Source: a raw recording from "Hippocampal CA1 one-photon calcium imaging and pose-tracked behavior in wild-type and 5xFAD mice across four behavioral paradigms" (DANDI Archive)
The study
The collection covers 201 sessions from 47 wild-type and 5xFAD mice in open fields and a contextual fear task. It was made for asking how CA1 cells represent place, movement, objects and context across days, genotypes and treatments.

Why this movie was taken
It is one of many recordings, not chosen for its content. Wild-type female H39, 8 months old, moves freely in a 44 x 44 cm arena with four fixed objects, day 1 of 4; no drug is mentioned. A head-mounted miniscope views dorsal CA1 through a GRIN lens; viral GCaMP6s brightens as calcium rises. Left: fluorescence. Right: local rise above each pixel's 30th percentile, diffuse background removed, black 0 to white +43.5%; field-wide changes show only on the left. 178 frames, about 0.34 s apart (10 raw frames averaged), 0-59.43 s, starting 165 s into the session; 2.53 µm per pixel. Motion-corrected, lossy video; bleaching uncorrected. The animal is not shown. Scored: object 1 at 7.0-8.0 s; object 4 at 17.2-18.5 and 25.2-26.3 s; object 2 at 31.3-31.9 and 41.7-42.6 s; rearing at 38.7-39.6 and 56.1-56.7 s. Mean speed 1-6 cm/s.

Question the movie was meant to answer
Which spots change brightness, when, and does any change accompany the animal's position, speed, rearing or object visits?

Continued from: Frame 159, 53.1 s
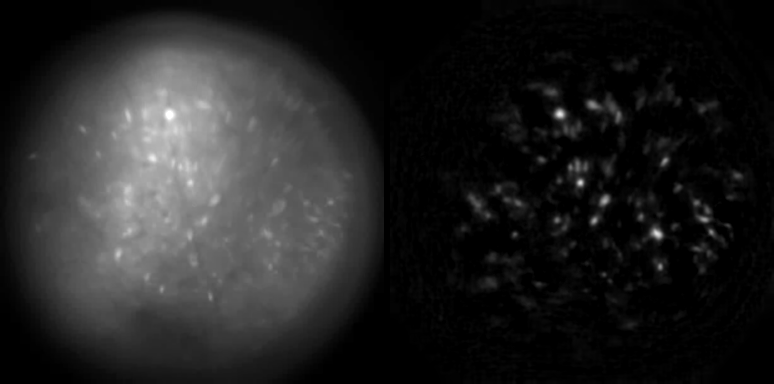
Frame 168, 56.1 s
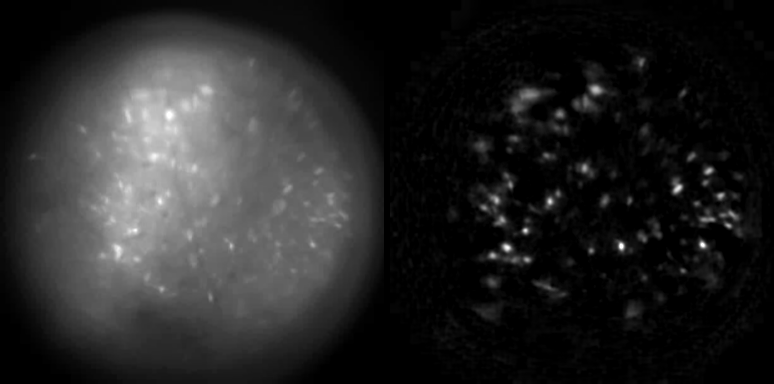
CA1 activity passes through a local series of cells between centre and edge, then spreads widely just before the rear (scored from 56.1 s). The cell bright there at 53.1 s peaks around 53.4-53.7 s. As it dims, dimmer neighbours on its central side brighten by 54.1-54.4 s, and a cell at the far end of that short chain becomes intense by 55.1-55.4 s and is still strong at 56.1 s. Shared input with staggered spiking could explain this sequence. Nearer the edge, another cell switches on by 53.4 s, is as bright as the chain to 54.1 s, then decays. A separate central cell switches on by 53.7 s and fades over more than a second, while the distant upper cell slowly loses calcium.

By 55.7 s a cell on the opposite side of centre and a group beyond it brighten, and edge cells join by 56.1 s, about a dozen cells rising steeply together. Most rises precede the scored rear, so movement towards it, speed or position are as plausible as rearing itself; the rest of the rear is still to come. Rim rings at 55.7 s and spreading upper patches suggest slight tissue or focus movement, making the diffuse gains uncertain.

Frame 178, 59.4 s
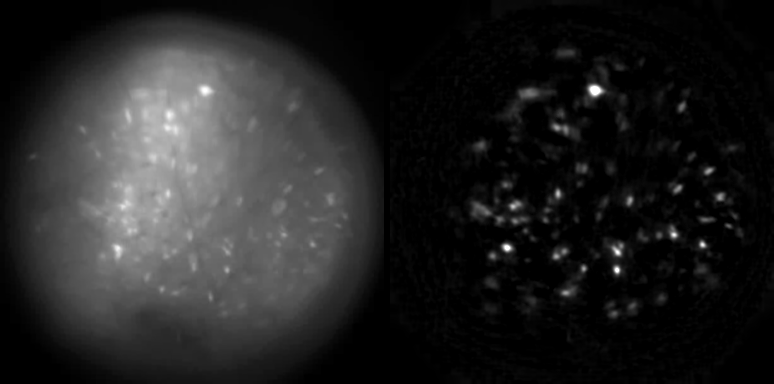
CA1 keeps several cells active through and after the rear (56.1-56.7 s), then recruits a new group below the centre. An upper cell, moderate as the rear begins, becomes intense during it and is still brightening in raw fluorescence at 59.4 s, which requires repeated spiking. A second cell, low on the opposite side, likewise becomes intense as the rear begins and stays so to 59.4 s. A cell nearer the centre rises alongside, holds to about 57.8 s, then fades as calcium clears.

A pair between centre and edge is strongest around 56.7-57.1 s and wanes after the rear, although one of the two had already fired at 54.7 s. They are not the pair of the first rear: those two cells are silent now, and these two were silent then. None of the cells that rose around the first rear rises again at this one, so this movie gives no support for rearing-tuned cells. In rats, hippocampal activity during rearing does matter for spatial memory (PMC10105745), but that does not require the same cells to fire at every rear.

Between 57.8 and 58.4 s, a compact cell and a small cluster just above it switch on nearly together, suggesting shared input; a cell toward the edge joins by 58.8 s. The mouse is slow and by the wall throughout. Across the minute, active cells turn over continually, some returning, without a demonstrated repeatable link to visits or rearing.

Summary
Dorsal CA1 cells fire sparsely, driven by CA3 and entorhinal input and restrained by interneurons. Spikes admit calcium, GCaMP6s brightens, and the signal outlasts firing: strong signals here typically lost half their brightness in about 1.5-4.5 s, so fading mostly reports clearance. Over the minute, a small, changing subset of cells carried the strongest activity, and some cells returned.

Early bursts passed between scattered cells (0-12.4 s), including an upper cell bright at 12.4 s. At 14.8 s the whole field brightened abruptly by about 7% as several cells fired. The clearest coincident recruitment after the opening second came at 19.1-19.8 s, just after the first object 4 visit. A compact pair burst at 27.5-27.9 s, and lower-border neighbours peaked separately at 29.5-31.9 s. Three central cells switched on almost together at 36.6 s but ran down separately, and the middle one fired again at 46.7-47.0 s. Single cells relayed activity (44-55 s) before broader recruitment around the second rear left an upper cell intense to 59.4 s. Non-firing cells stayed about equally sharp and lost only about 3% of their brightness, so focus and bleaching matter mainly for weak changes.

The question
Partly. The movie clearly shows which spots brighten and when: compare the upper cell at 12.4 s, the central cells at 36.3-37.6 s and the upper cell at 56.1-59.4 s. It does not establish a link to visits or rearing. Two compact cells brightened with object 2 contact by 31.9 s but stayed near baseline at 41.7-42.6 s. One cell below the centre rose at both object 2 visits, but it was brighter at 19.8 s without contact, and chance could give one such cell. No cell rose at both object 4 visits or at both rears; the pairs seen at the two rears are different cells. Object 1 had only one visit. Many rises preceded the scored event.

Position and speed can be tested only coarsely, from scored zones and 2 s mean speeds. No more cells favoured the centre zone or its surroundings than chance predicts. Compact activity tended to be lower at higher speed (rank correlation -0.47), but three of four other recordings showed almost no such relation. Field-wide fluorescence tended to rise with speed here (0.38) and in all four others (0.35-0.75); neuropil activity, blood flow and tissue movement could each cause that.

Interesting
1. *Partly repeated ensemble.* The middle and lowest of the three central cells fired together at 14.8-15.4 s and again with the upper one at 36.6 s; at 46.7 s the middle one fired alone. After the second burst the upper one spiked on while the others mostly decayed. Shared input with changing excitability or inhibition could explain this; closeness alone may not, since neighbouring CA1 place cells are no more alike than distant ones (PMC12933062). The timing is clear, the cause a guess. Test: spike inference at full frame rate, and whether these cells co-fire across days.

2. *Coincident recruitment at 19.1-19.8 s and the field-wide step at 14.8 s.* About 14 cells rose steeply together at 19.5-19.8 s, more than in shuffled traces, as the mouse left a corner for the centre. A sharp-wave ripple is one possibility, but CA1 ensembles also synchronise outside ripples detected in the opposite hemisphere, during immobility and locomotion in a new place (PMC12517686). The 14.8 s step involved fewer cells but the whole field, so neuropil, blood flow or movement are candidates. Test: simultaneous field-potential recording, unaveraged frames and a calcium-independent channel.

3. *Bright but apparently unresponsive spots.* A few spots, several near the rim, stay bright in raw fluorescence from 0.0 to 59.4 s without strong local rises. They could be silent cells, indicator-overfilled or unhealthy cells, or autofluorescence. The steadiness is clear, the identity unknown. Test: whole-session and cross-day traces, calcium-independent excitation, and histology for nuclear GCaMP.

